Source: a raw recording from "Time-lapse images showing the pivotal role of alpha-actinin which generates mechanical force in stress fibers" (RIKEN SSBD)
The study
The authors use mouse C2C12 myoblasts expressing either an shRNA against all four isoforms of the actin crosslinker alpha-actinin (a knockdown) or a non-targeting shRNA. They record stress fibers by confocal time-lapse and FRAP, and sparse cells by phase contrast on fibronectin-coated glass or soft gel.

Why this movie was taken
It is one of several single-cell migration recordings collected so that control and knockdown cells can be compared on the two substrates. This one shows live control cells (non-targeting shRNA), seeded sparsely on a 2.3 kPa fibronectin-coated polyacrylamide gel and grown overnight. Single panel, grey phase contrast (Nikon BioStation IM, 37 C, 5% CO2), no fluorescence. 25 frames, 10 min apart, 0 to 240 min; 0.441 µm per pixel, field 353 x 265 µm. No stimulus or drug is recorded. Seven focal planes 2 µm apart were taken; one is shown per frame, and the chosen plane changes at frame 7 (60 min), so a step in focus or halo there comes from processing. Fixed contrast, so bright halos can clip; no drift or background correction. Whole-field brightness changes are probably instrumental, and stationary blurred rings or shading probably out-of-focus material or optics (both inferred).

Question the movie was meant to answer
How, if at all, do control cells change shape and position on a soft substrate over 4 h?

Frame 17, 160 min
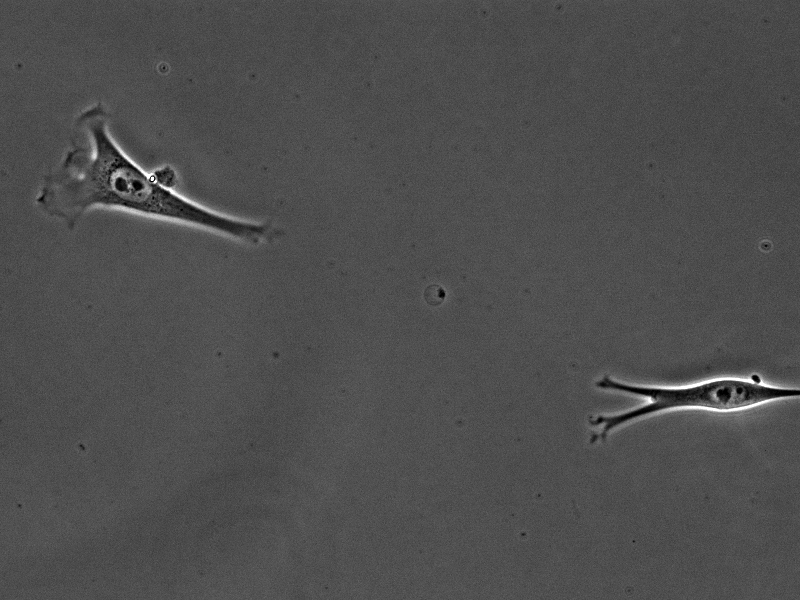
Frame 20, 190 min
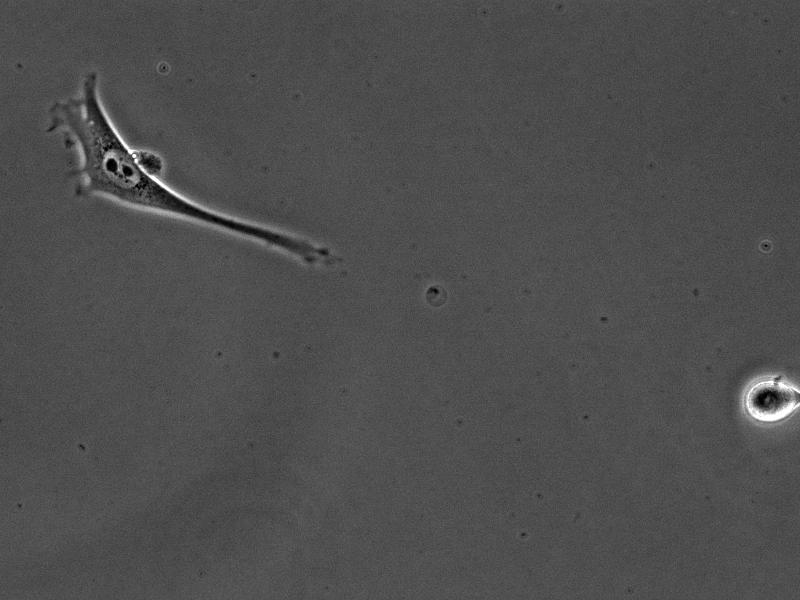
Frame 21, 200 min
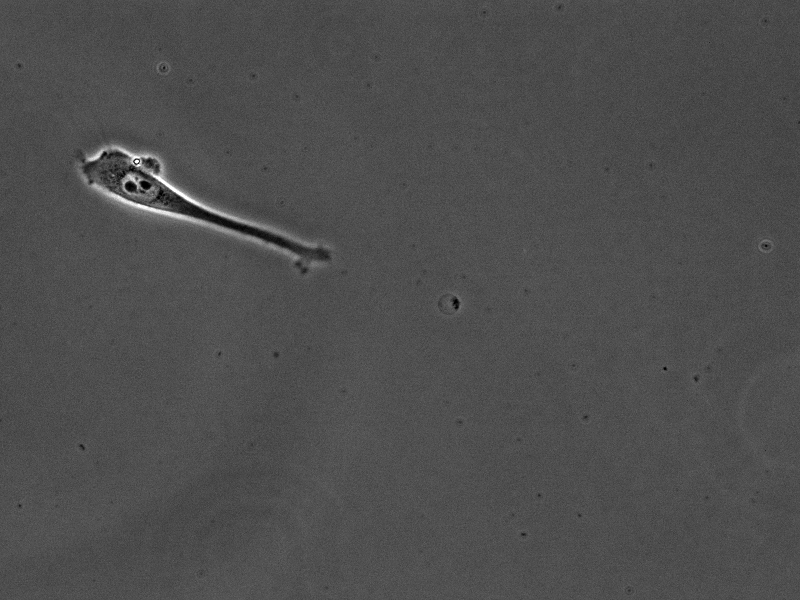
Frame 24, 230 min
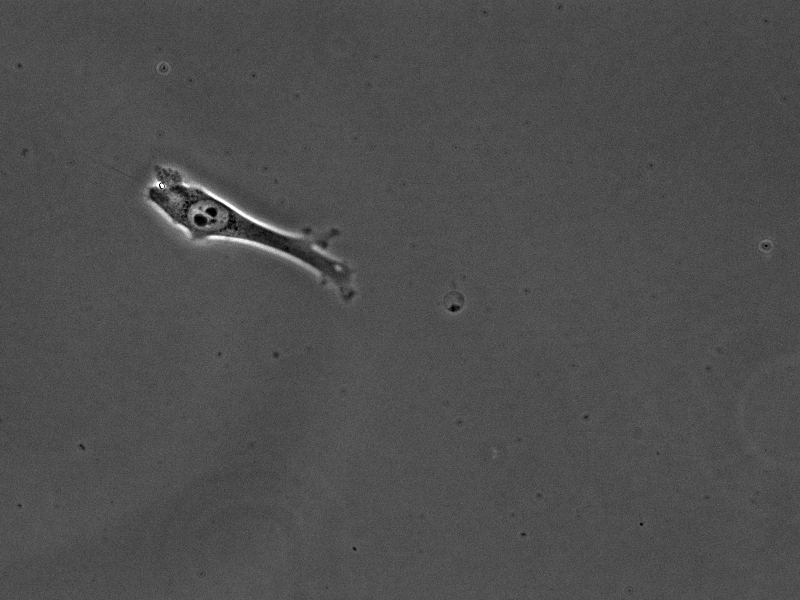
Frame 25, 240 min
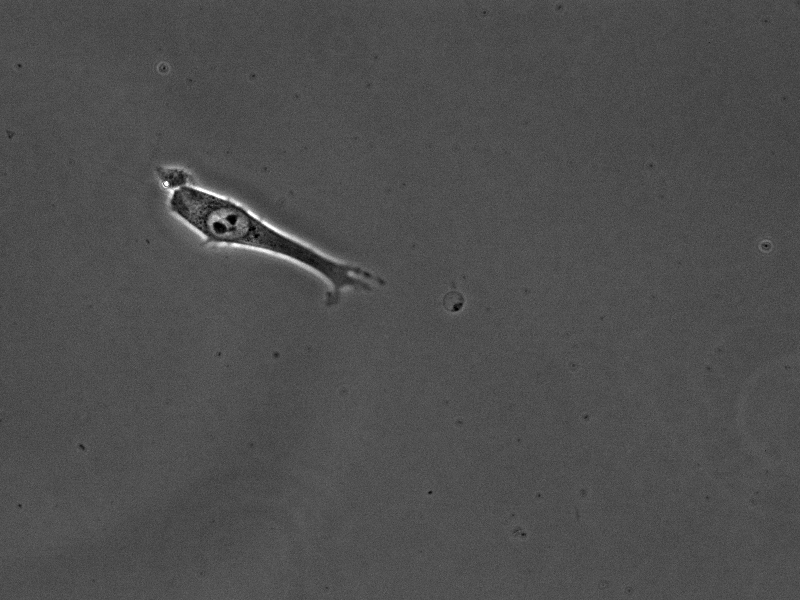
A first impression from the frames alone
The nucleus appears to rotate as the old front collapses and the cell reverses. Seen: at 170-190 min the line through the two large nucleoli lies nearly along the cell's long axis. By 200 min, the frame in which the front collapses, it is tilted clearly the other way and stays tilted to 240 min, while the cell axis hardly changes. By eye the swing is roughly 40 degrees, most of it within one 10 min interval. The larger nucleolus, on the leading side before the reversal, is on the trailing side afterward, so the nucleus did not turn end for end with the polarity. Known: microtubule motors and actomyosin can rotate and position nuclei in migrating cells. Inference: an imbalance of cytoskeletal pull on the nucleus, released when the front anchors failed, could have turned it. The rotation may accompany or precede the polarity switch rather than follow it. The notes treat the nucleus only as a position marker.

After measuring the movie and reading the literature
Nucleus turns about 50 degrees during cell reversal
In one crawling muscle-precursor cell the nucleus turned about 50 degrees within 20 minutes as the front collapsed and the cell reversed, but two other control nuclei turned much further without such a reversal and one other reversing cell hardly turned its nucleus at that moment.

First what is missing: this is one event in one cell, the seven-plane stack was not available, and nothing here labels or perturbs the cytoskeleton. Cause and mechanism are untested.

The nucleus does turn when the front of this control myoblast collapses. The axis through its two large nucleoli goes from +19 degrees at 190 min to -8 at 200 and -33 at 210, and stays between -24 and -37. Registration of the nuclear texture gives -25 and -24 degrees. With the nucleoli masked, the small spots give -48 over both steps, but the single steps (-21 with a weak fit, -42) do not support an even split. No focal-plane switch is recorded here and frames are single planes, not projections or averages; the choice of one plane could hide a modest tilt, which the slightly reduced nucleolar spacing (7.1 to 6.3-6.8 um) allows, but is unlikely to create a 50 degree turn.

Two details of the first reading change. The swing is about 52 degrees over two intervals, not 40 mostly in one. And the cell body near the nucleus does realign, by 18 degrees within 40 um but only 8 within 24 um, so realignment accounts for part of the first step and almost none of the second. Before the collapse the nucleolar axis kept an offset of -23 +/- 4 degrees to the local axis for 160 min, afterward -56 +/- 5, in 1 of 1 cell and with a window chosen after looking. The nucleus's motion reverses in the same intervals, so order cannot be resolved.

Counts against a link to reversal: in 2 other control cells not seen to reverse like this, nuclei turned 291 and 252 degrees net, each with 8 of 24 steps of 20 degrees or more. Of 2 reversing cells measured, only this one turned its nucleus at the reversal. The other, a daughter cell in 0204_12, kept its bar nucleolus at 67-69 degrees across 160-180 min at one threshold, although other thresholds read up to 80 at 180 min, it had turned about 22 degrees at 140-150 min, before reversing, and it read 88 by 240 min. The first reader's refutation asked for equal swings in steady crawling; these came from anchored or multipolar cells, so it is met only in part.

The best explanation is ordinary reorientation on loss of shape constraint with additional slip; active torque and coincidence remain open. Nearest opened paper: PMC3972233, where glioma nuclei reverse without rotating. A dynein study of nuclear rotation in motile fibroblasts is known here only by title (PMC2819424). What is left as new is a single documented case.

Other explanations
1) Active turning by dynein/microtubules or actomyosin as part of repolarisation. For: the slip goes on after the body has straightened. Against: in 1 of 2 reversing cells the nucleus did not turn at the reversal, and 2 control nuclei turn without one. Untested, not excluded. About 0.22.
2) Chance coincidence of background rotation with reversal. For: steps of 20 degrees or more are common in two other control cells (8 of 24 each). Against: this cell had none above 11 degrees in the previous 190 min. About 0.18.
3) Artefact (focus, nucleolar shape change, tumbling). For: slight fall in nucleolar spacing, weak masked fit for the first step. Against: masked fit over both steps, no plane switch recorded then. About 0.05 as the main cause; a contribution is possible.

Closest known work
Nearest opened: PMC3972233 (passages): glioma nuclei on adhesive lines reverse, usually before the centrosome, and a movie legend says the nucleus does not rotate during oscillations. Same: nucleus at reversal in bipolar cells. Differs: no rotation, other cells. Left as new: one myoblast on soft gel in which the nucleus does turn at the reversal, with a measured offset before and after.
Levy and Holzbaur 2008, 'Dynein drives nuclear rotation during forward progression of motile fibroblasts' (PMC2819424): title seen in the reference list of PMC3972233, could not be opened. Closest by title; by its title it concerns forward progression, not reversal.
PMC6373915 (passages): fibroblast nuclear long axis reorients after a topography change, over hours, ROCK-dependent. Same: nuclear axis follows cell alignment. Differs: slow, population averages.
PMC8963884 (passage): Nucleus-Golgi axis reorients to a new Cdc42 front over about 3 h. Differs: organelle axis.
PMC7195445 (one passage): nothing on rotation in the passage returned.

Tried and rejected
Automatic tracking of the main cell drifted onto attached debris after 120 min and was discarded; checks were used instead. The left cell of the main movie was lost after 50 min. Knockdown 0207_4 had low registration scores (often 0.5-0.7) and is not counted. Rejected as full explanations: nucleolar shape change (masked registration) and rigid turning of the whole cell (axis changes 6-8 degrees). My own stronger statement that the first step mostly follows the body was dropped, because it holds at 40 um radius but not at 24 um. Some steps in the comparison cells are large (47 and 64 degrees in 0207_9); sums rely on derotated overlays.

